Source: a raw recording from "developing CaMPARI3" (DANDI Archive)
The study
CaMPARI is a fluorescent calcium sensor that violet light converts permanently from green to red while calcium is high. It also dims reversibly on binding calcium, so active neurons get darker (opposite to GCaMP). To develop CaMPARI3, CaMPARI1 and candidate variants were expressed in mice with viral vectors and compared by two-photon imaging in living visual cortex.

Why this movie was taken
It is one of many such recordings. Living mouse phpV12-6 (P60, sex not known) carries CaMPARI1 variant 12 from retro-orbital PHP.N virus. Visual cortex, 150 µm deep by the recording's name, 950 nm, recorded during visual stimulation (type and timing not stored). Left: fluorescence. Right: same area, dimming below each pixel's 85th percentile in noise units, 1 (black) to 10 (white), so a calcium rise would look white. Raw frames 1-1800 of 9640 at 30 Hz, 12 averaged per frame: 150 frames, 0 to 59.6 s. Crop 172x172 of 512x512 pixels, enlarged 2-fold, placed to include the clearest local dip in the authors' traces. Smoothed in time and space; fixed contrast; no scale. Motion and bleaching are uncorrected; noise, tissue movement, bleaching, stray light or vessel shadows can also show at right.

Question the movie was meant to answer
Does this variant's fluorescence change during visual stimulation, and if so where and when?

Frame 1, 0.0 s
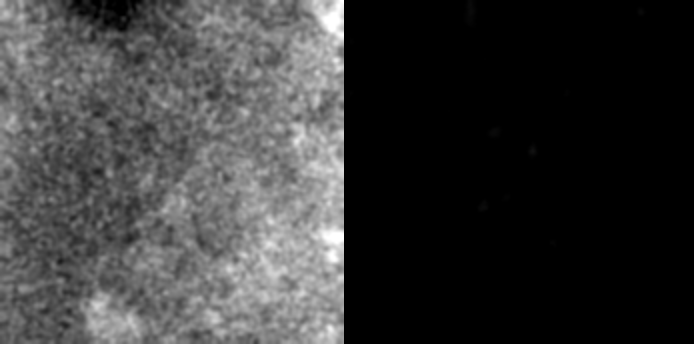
This is a patch of living visual cortex about 150 µm down, probably upper layer 2/3, where neuron cell bodies sit in a dense felt of dendrites, axons and synapses (neuropil). Retro-orbital PHP.N virus reached the brain through the blood and made cells produce CaMPARI1 variant 12. When such a neuron fires, voltage-gated channels admit calcium. Calcium binds the sensor's calmodulin, which grips its partner peptide and shifts the chromophore toward a darker form; as pumps and exchangers clear calcium, brightness should return. The experiment asks whether visual input drives enough calcium for this variant to report it without violet conversion.

Now the sensor is near its bright, low-calcium level: the dimming map is almost wholly black, with only faint specks no stronger than expected from noise. Unbleached sensor early in the recording could also help keep it black. Variant 12 fills the tissue as diffuse, grainy signal, most likely neuropil, with a few brighter patches near the edges that may be cell bodies expressing more sensor. The dark area at the upper border excludes sensor and is probably a blood vessel or its shadow. No response is visible yet, and whether a stimulus is on is unknown.

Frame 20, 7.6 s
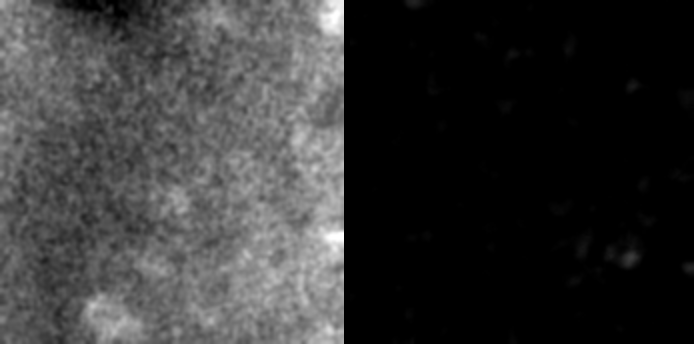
A cell-sized body in the lower-right neuropil now dims, and calcium entering an active neuron is the best explanation. The body is a faint ring around a darker centre, about as wide as the brighter probable cell near the lower border, as expected of a neuron with a little sensor in its cytoplasm and less in its nucleus. Its signal falls by almost 5% between 6.0 and 7.2-7.6 s, while the surrounding tissue loses only about 1%. The dimming fills the body and stops near its outline. The tissue neither shifts nor blurs detectably, so movement is unlikely; an active knot of dendrites and axons at the same place remains possible. Without stimulus times, a visual cause cannot be assigned.

Earlier, the whole patch lost nearly 3% of its signal by 2.4 s and regained about 1% by 5.6 s, so the faint specks at 2.4 s belong to a general dip. Fast bleaching or light-driven switching of some sensor into a dark state could start such a fall, as cyan light does in the related protein mEos4b (PMC10933604); the partial return needs another cause.

The probable cell near the lower border shows no comparable dip.

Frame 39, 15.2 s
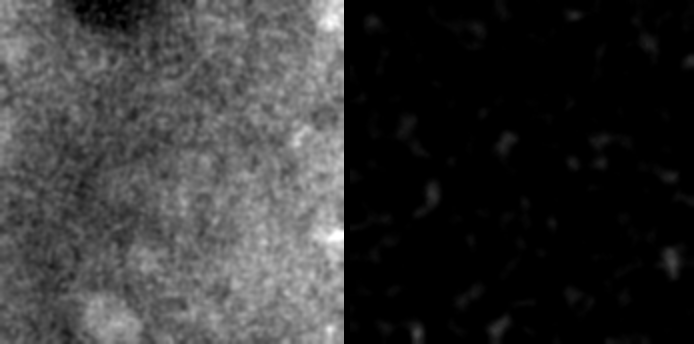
The cell-sized body in the lower right regains its brightness, completing a rise and decay like a calcium transient. It brightens from 7.6 s and by 9.2 s has lost most of its difference from its surroundings, which is gone by about 11 s. Pumps and exchangers clearing calcium over a few seconds would do this, slowed by a sensor that releases calcium slowly (PMC6202339). A local drop lasting about 3 s and confined to one body is hard to explain by bleaching, which would not reverse, or by movement, because its neighbours stay in place.

Meanwhile the whole patch loses about 2% of its signal between 8.8 s and its low at 13.2 s, counting from the level at 5.6 s, and regains about a third of that by 15.2 s. All parts change together, so the scattered faint patches on the map are noise on a shared fall. Neuropil activity, bleaching, changing blood volume or unsteady excitation could each contribute.

The probable cell near the lower border follows this shared fall without a distinct dip of its own.

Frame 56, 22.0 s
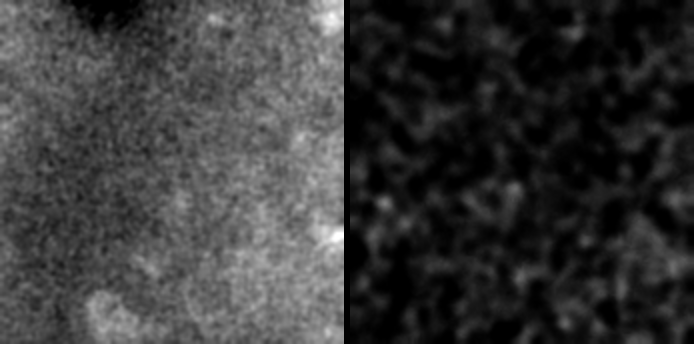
The whole tissue patch dims in one step, the largest general change since the opening seconds: its signal falls about 1.6% from 20.4 to 22.0 s, after a slower fall from about 15.2 s and a slight recovery at 20.0-20.4 s. Neuropil in every quarter and the probable cell near the lower border lose a similar fraction together. Many axons and dendrites taking in calcium at once could do this, but so could more blood above the imaged plane absorbing light, or weaker excitation. In mouse visual cortex expressing GFP, which does not sense calcium, full-field gratings also lowered two-photon signal (PMC12119086), so a general fall is not proof of activity.

The map looks strongest in the lower right because that tissue holds more sensor, and an equal fractional loss there stands further above noise. Individual bright spots on the map change place as noise would.

The probable cell keeps its ring of cytoplasm around a darker nucleus. It dims with the field, so it gives no separate sign of firing.

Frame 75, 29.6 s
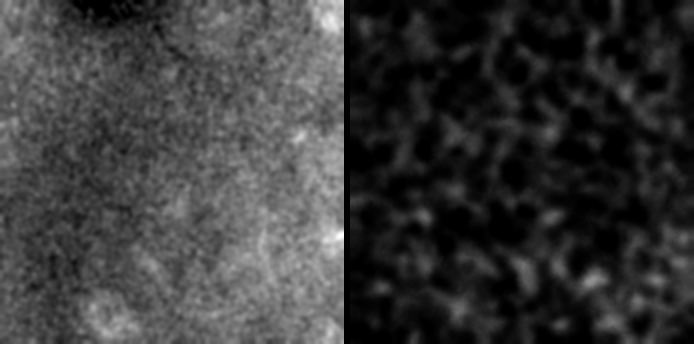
The tissue stays at its lower brightness after the step at 22 s and fluctuates around it: the general signal dips slightly at 26.0 s, recovers by 28.0 s and ends within about 0.2% of its 22 s level. Bleaching alone would keep falling, and a brief calcium transient should clear, so this plateau points to some lasting change, such as altered blood volume, excitation or resting calcium, perhaps with slow bleaching.

The lower right again looks strongest on the map. It loses about the same fraction as the rest and carries more sensor, so this does not show a more active region. Local spots, including those at 29.6 s, change place and are no stronger than expected from noise. The cell-sized body that dimmed at 7.6 s shows no second transient.

The probable cell near the lower border dims slightly more than its surroundings at times, by 1% or less, which is no more than equal-sized areas elsewhere. Its ring persists when several seconds are considered together, so single-frame changes in its outline are noise and not evidence that it moved.

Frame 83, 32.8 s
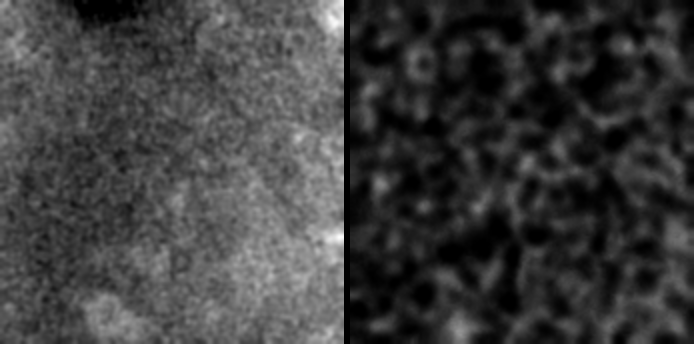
The whole patch dims slightly twice, at about 30.8 and 32.4-32.8 s, recovering between at 31.6 s. The second dip is the deeper, about 0.8%, and every quarter shares it. Calcium entering many fine processes together could do this, but so could blood volume or excitation changing over a second or so. The recovery at 31.6 s excludes bleaching as the sole cause.

The map is still strongest in the lower right at 32.8 s, as expected where more sensor is present; the other quarters have dimmed too, which makes the pattern look more even.

A patch beside the bright structure at the right edge is most distinct around 30.4 s and overlaps the margin of the body that dimmed at 7.6 s. Renewed calcium there is possible, but the change is much weaker and similar patches arise elsewhere by chance.

The probable cell near the lower border dips with the field at 32.8 s and gives no separate sign of firing. No shift or defocus stands out from noise.

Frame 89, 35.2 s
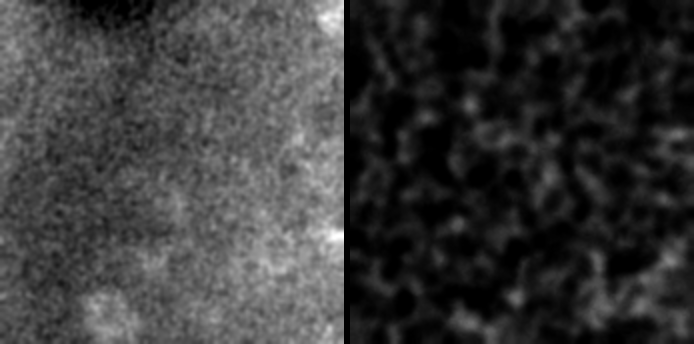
The tissue regains some brightness after the dip at 32.8 s, about 0.8% by 34.4-35.2 s. The upper and lower parts recover by similar amounts, so the patch of dimming left in the lower right is mostly the same region looking stronger because it carries more sensor, not a group of processes staying active.

Calcium clearing from many axons and dendrites within one or two seconds could produce this recovery. So could blood volume or excitation returning to an earlier level; irreversible bleaching could not. Because the recovery is shared, it does not identify any responding cell.

The probable cell near the lower border brightens with its surroundings, and the dimming over it fades without any separate transient. Small changes in the outline of the bright structure at the right edge are within noise, so they do not support tissue displacement.

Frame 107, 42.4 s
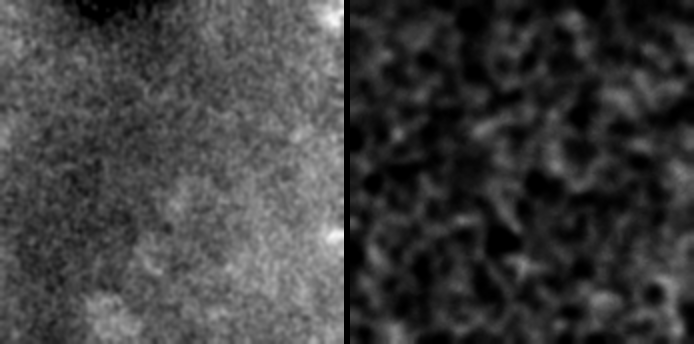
The tissue brightness rises and falls by less than 1% until about 42 s, then dips lower: it peaks at 36.0 and 39.2 s, falls at about 38.0 and 40.4 s, and by 42.4 s is about 1% below the 39.2 s level. All parts follow together. Shared activity in axons and dendrites, perhaps with changes of arousal, could fluctuate like this, but slow changes in blood volume or excitation would look the same. The rises show that bleaching is not the only cause.

The dimming does not move to the left side at 37.6 s; the lower right remains strongest, as expected where there is more sensor. A small patch in the right-hand neuropil at 40.8 s is among the stronger local changes, but lies within the range of chance.

The probable cell near the lower border stays ring-like over several seconds and follows the general signal, without a dip of its own. No neuron can be singled out as active here.

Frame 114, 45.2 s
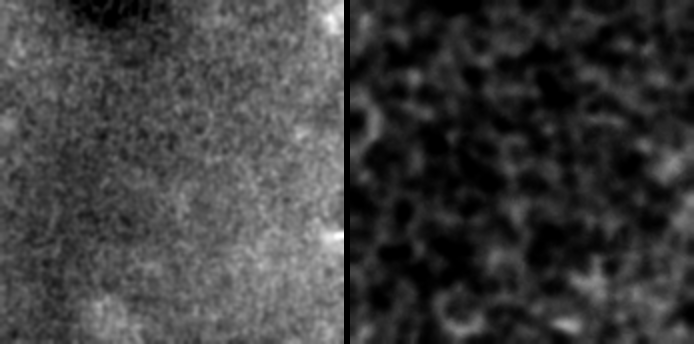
The tissue stays dim after the fall at 42 s. Its signal recovers by only about 0.3% from 42.8 to 45.2 s, so most of what lowered it persists, whether calcium in many fine processes, blood above the plane or weaker excitation. The upper and left parts regain very little. The apparent movement of lower-right dimming between patches is noise on tissue that carries more sensor, and it follows no fixed set of processes.

The probable cell near the lower border averages roughly 1% below its surroundings around 43.6 s and again near 45.2 s, with a brief return at 44.4 s. A partial ring of dimming appears over it at 44.8-45.2 s. Calcium in cytoplasm around a nucleus could make that shape, so weak firing is possible. However, areas of the same size elsewhere vary as much, and the change is far smaller and less complete than the transient in the lower-right body at 7.6 s. Changes in the cell's outline are also within noise, so they support neither firing nor movement.

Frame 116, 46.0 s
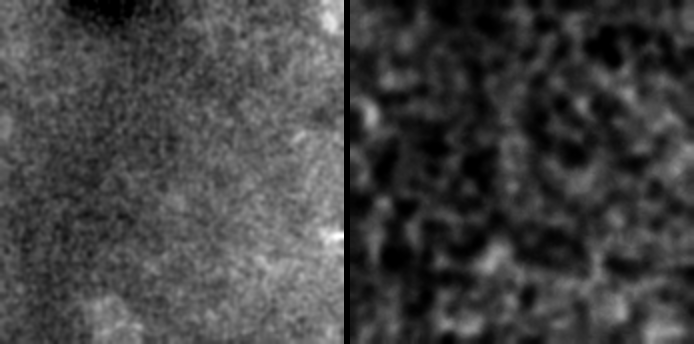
The whole patch dims abruptly again, by about 0.5% within 0.4 s at 46.0 s, with every quarter taking part. Calcium entry into many axons and dendrites could begin this quickly, but a change in excitation or in light absorption by blood would also reach all of them together. No cell or process stands out from the shared fall.

A dim arc strengthens beside the small bright spot at the left edge. One process losing signal or moving could make an arc, but the apparent slip of this spot is within noise for so faint a structure, and the rest of the tissue keeps its place to within a small fraction of a cell's width. A general sideways shift is therefore not supported.

The partial ring of dimming over the probable cell near the lower border breaks up into weak spots while the cell stays ring-like. This loss is no clearer than noise, so it shows neither calcium clearance nor firing.

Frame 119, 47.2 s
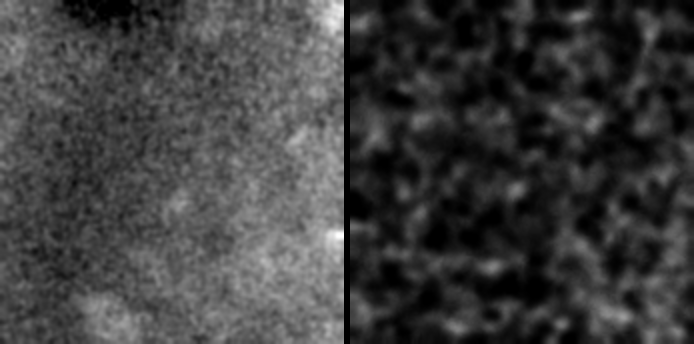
The tissue reaches its lowest general brightness so far at 46.4 s, about 5% below its level near 5 s, then regains about 0.7% by 47.2 s. All quarters turn together. Clearance of calcium from many axons and dendrites could act within a second, but the cause could equally lie in blood volume or excitation. The reversal rules out bleaching as the sole cause of this dip.

A compact dim patch up and to the right of the probable cell shrinks after 46.4 s, and short line-like dimmings appear at 46.8 s and weaken. Active neurites could look like this, but no matching process shows in the fluorescence and such shapes arise from smoothed noise.

The probable cell near the lower border follows the general signal and has no separate transient. The tissue keeps its place and sharpness within noise, so a movement explanation also lacks support.

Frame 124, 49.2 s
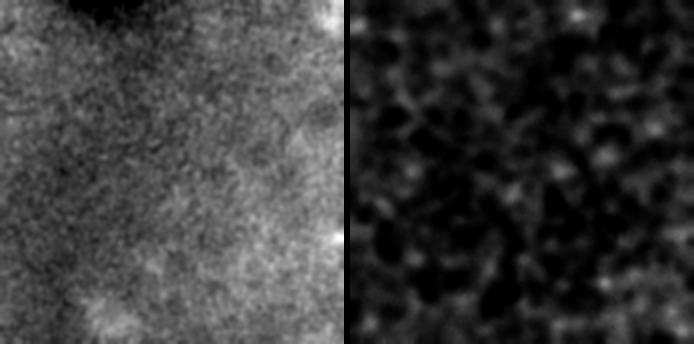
The tissue continues to brighten from 47.6 to 49.2 s, gaining about 0.5%, and the dimming weakens in every quarter. Calcium clearing from many axons and dendrites fits, but so does blood volume or excitation returning toward an earlier level; bleaching cannot reverse.

Small rounded sensor-poor areas are visible in the right-hand neuropil. They are probably unlabelled cell bodies, nuclei or small vessels. They are present through the earlier part of the recording as well, though noise makes some look darker at this moment, so they do not show a new depth entering focus. The small dim spots near them do not exceed chance.

The probable cell near the lower border brightens with the field. Dimming along its lower edge largely fades without ever having filled the cell, so there is still no sign that it fired. The cell-sized body in the lower right also brightens without a new transient.

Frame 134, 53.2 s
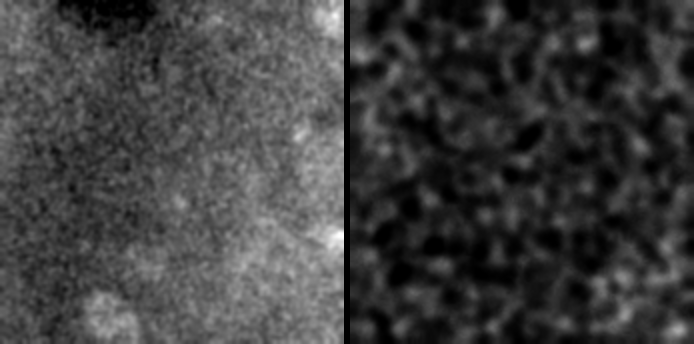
The tissue holds the brightness it regained until about 52.4 s, then dims quickly by about 1% by 53.2 s. All quarters take part, and in fractional terms the lower right dims no more than the others. A burst of calcium entry into many axons and dendrites could do this, and so could a rapid change in blood volume or excitation. Arousal can drive both neural activity and blood flow, but neither the animal's state nor the stimulus is recorded here.

Thin curved dimmings in the upper-right neuropil at 51.2 s partly persist at 52.0 s and then fade. They resemble neurites, but no matching process shows in the fluorescence and they do not exceed chance.

The probable cell near the lower border dims less than the field during this fall, so it does not fire strongly. Its crisp ring at 53.2 s is the same ring present throughout, made clearer or fainter by noise. The dip therefore does not mark the tissue returning to a particular depth.

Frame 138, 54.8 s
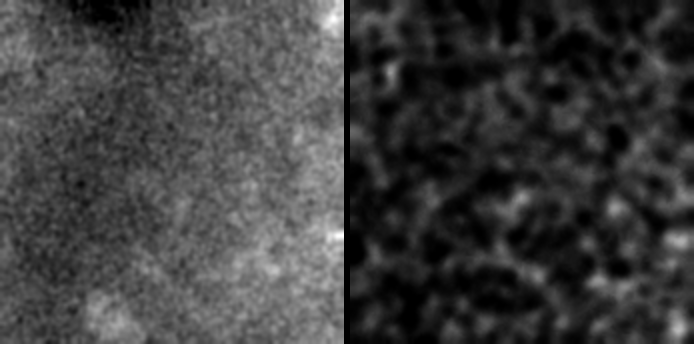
The tissue reaches the bottom of this dip at 53.6 s, then regains about 0.5% by 54.8 s, in all parts. Calcium clearing from many axons and dendrites could do this, as could a change in blood volume or excitation. The map stays strongest in the lower right and right edge, where more sensor makes a similar fractional loss stand out.

A short line of dimming in the centre, clearest at 54.0-54.4 s, lies against the small central spot. An active neurite could look like this, but the line is no stronger than expected from noise and becomes a rounder spot within a second. A compact dim spot in the upper-left neuropil holds its place from 53.6 s without a matching bright structure; temporal smoothing could prolong noise for that long.

The probable cell near the lower border does not dim with a transient of its own. The vessel-like dark area looks smaller, but its apparent size varies as much at other times, so a change in vessel diameter is not shown.

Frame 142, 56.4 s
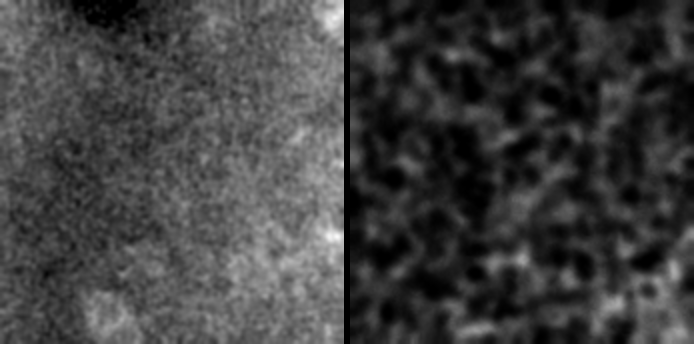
The tissue stays dim: its signal eases slightly to a second low at 56.0 s, about 0.3% below 54.8 s, and barely recovers by 56.4 s. Continued calcium in many fine processes is possible, but so is a lasting change in blood volume or excitation. The map gathers toward the lower-right corner, which carries the most sensor; the fractional loss there is similar to that elsewhere.

A compact dim spot in the right-hand neuropil is strongest at 55.2 s, becomes a short hook by 55.6 s and breaks up by 56.4 s. Calcium in a bent neurite could do this, but no matching process shows and similar spots arise by chance.

A dim patch overlaps the probable cell near the lower border and lies along its lower part by 56.4 s. The cell as a whole dips at about 55.6 s, by some 2% from its level a second earlier, more than the field does. Weak firing is possible, but areas of the same size elsewhere vary as much, so it remains unproven.

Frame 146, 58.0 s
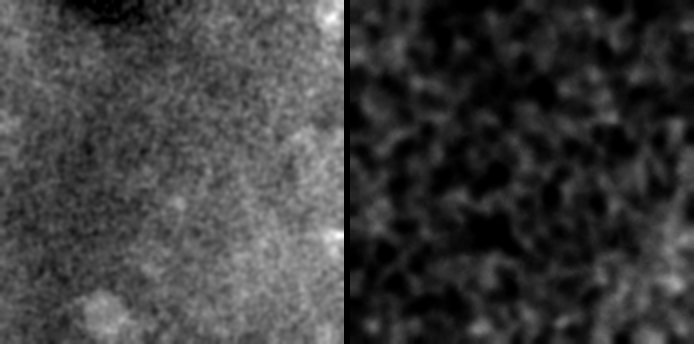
The tissue remains dim until 57.6 s, then begins to brighten, gaining about 0.3% by 58.0 s. The recovery is shared by all quarters, though the map still shows the lower right most strongly. The merged patch beside and below the bright right-edge structure at 57.2-57.6 s lies where the sensor is abundant. Calcium lingering in a local group of axons and dendrites is possible, but its excess over the shared dimming is within noise.

The probable cell near the lower border brightens by about 2.5% from its low near 55.6 s to 57.6-58.0 s, while the field gains only about 0.4%. Recovery from a small calcium load could look like this. Areas of the same size elsewhere drift by similar amounts, so this does not establish that the cell had fired.

Its filled, rounder outline at 58.0 s is within the range noise produces, and the tissue shows no detectable shift that would explain it as movement.

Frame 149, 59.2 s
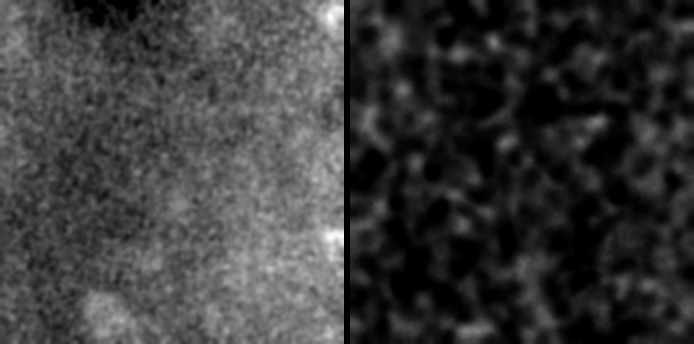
The tissue continues to brighten, by about 0.3% from 58.4 to 59.2 s, and the lower right recovers most, leaving only faint spots. Calcium cleared from a local group of axons and dendrites could recover this fast, and bleaching alone could not. The regional excess is small, however, and falls near the end of the recording, where less averaging leaves more noise. A compact dim spot there at 58.4 s fades over the next 0.8 s without a matching process.

The probable cell near the lower border follows no clear transient. A weak dim patch reappears along its lower edge without filling it, so firing is unproven.

Across this minute, variant 12 reports one local change that stands well above noise: the cell-sized body in the lower right that dimmed from 6.0 to 7.6 s and recovered over the next few seconds. The rest is a shared slow loss with small general fluctuations. Without stimulus times neither can be tied to vision, and weaker responses could still be hidden.

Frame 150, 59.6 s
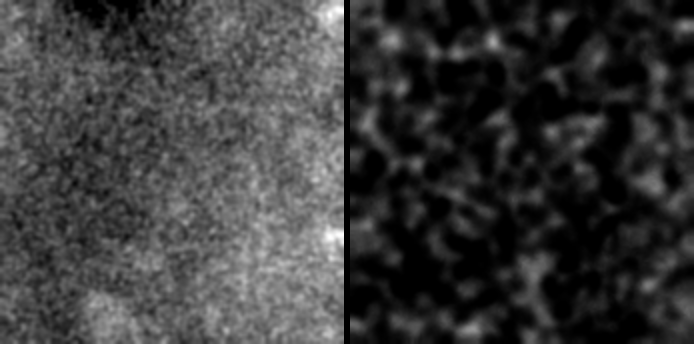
The tissue does not dim again at the end: its general signal rises slightly from 59.2 to 59.6 s, and the lower right keeps the brightness it has regained. Several weak dim patches strengthen in the right-hand neuropil and nearer the upper border. A little calcium entering local axons and dendrites could do this, but no matching process shows in the fluorescence. The final image is noisier because it has fewer neighbours to be averaged with, which would sharpen such patches and also roughen the probable cell near the lower border.

Weak dimming stays along that cell's lower edge without filling it. A firing neuron should dim through its whole cytoplasm, so this is not evidence of activity.

The recording ends with the tissue about 4% below its level near 5 s. This last change adds no response, and the early transient in the lower-right body remains the only clear local candidate.

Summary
Neurons in upper visual cortex express variant 12, which should darken when firing admits calcium and brighten as pumps and exchangers clear it. Most signal comes from neuropil, the felt of axons and dendrites. One brighter probable cell body lies near the lower border, and a fainter ring-shaped body of similar size lies in the lower right. The whole patch loses nearly 3% of its signal in the first 2.4 s and partly recovers. From 6.0 to 7.6 s the faint lower-right body dims by almost 5%, several times more than its surroundings; it has mostly caught up with them by 9.2 s and fully by about 11 s. After that, changes are general: a low at 13.2 s, the largest later step at 20.4-22.0 s, then a plateau with small dips (32.8, 43, 46.4, 53.6 and 56.0 s) and recoveries (36.0, 49-52 and 59 s). By the end the signal is about 4% below its level near 5 s. These are fractions of recorded brightness; the detector's dark level is unknown, so true fractional changes are larger. The recoveries show that bleaching is not the only cause. The tissue holds its position and focus within noise, and the brighter probable cell stays ring-like without a clear transient.

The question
Yes, fluorescence changes, and one change is a good candidate for a neuron's response: the lower-right body, at 6.0 to about 9-11 s. It is the only local dip well above noise, it matches a cell-sized outline, and it recovers; small shifts or defocus would not produce it. Another recording of variant 12, from a different mouse, shows a bright cell dimming as a whole for several seconds, so this kind of event is within the sensor's reach. Whether vision caused it is not shown, because stimulus times are missing and it happens clearly only once. In other work, CaMPARI1 dimmed in some visual-cortex neurons during drifting gratings, with a median peak near 10% (PMC9871923). The slower general dimming affects all parts in proportion to their brightness. The lower right looks strongest on the map mainly because it holds more sensor. Shared neuropil calcium, bleaching, blood volume and excitation cannot be separated here.

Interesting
1. The faint lower-right body dims and recovers within about 3-5 s. I think it is a weakly labelled neuron taking in calcium, with moderate confidence; a knot of active dendrites and axons is the main alternative. Stimulus times, the rest of the recording to look for repeats, and a calcium-insensitive second fluorophore would test this.

2. The general signal dips and recovers by about 1% over seconds. I am fairly sure of the fluctuations, but not their cause. In mouse visual cortex, GFP, which does not sense calcium, also dimmed during full-field gratings, and blood volume was a likely reason (PMC12119086). The second fluorophore, labelled plasma and a record of laser power would separate these.

3. The brighter probable cell is partly dimmed around 43-46 and 55-56 s, by amounts that areas elsewhere also show. Weak calcium entry is possible, with low confidence; simultaneous electrical recording would decide.

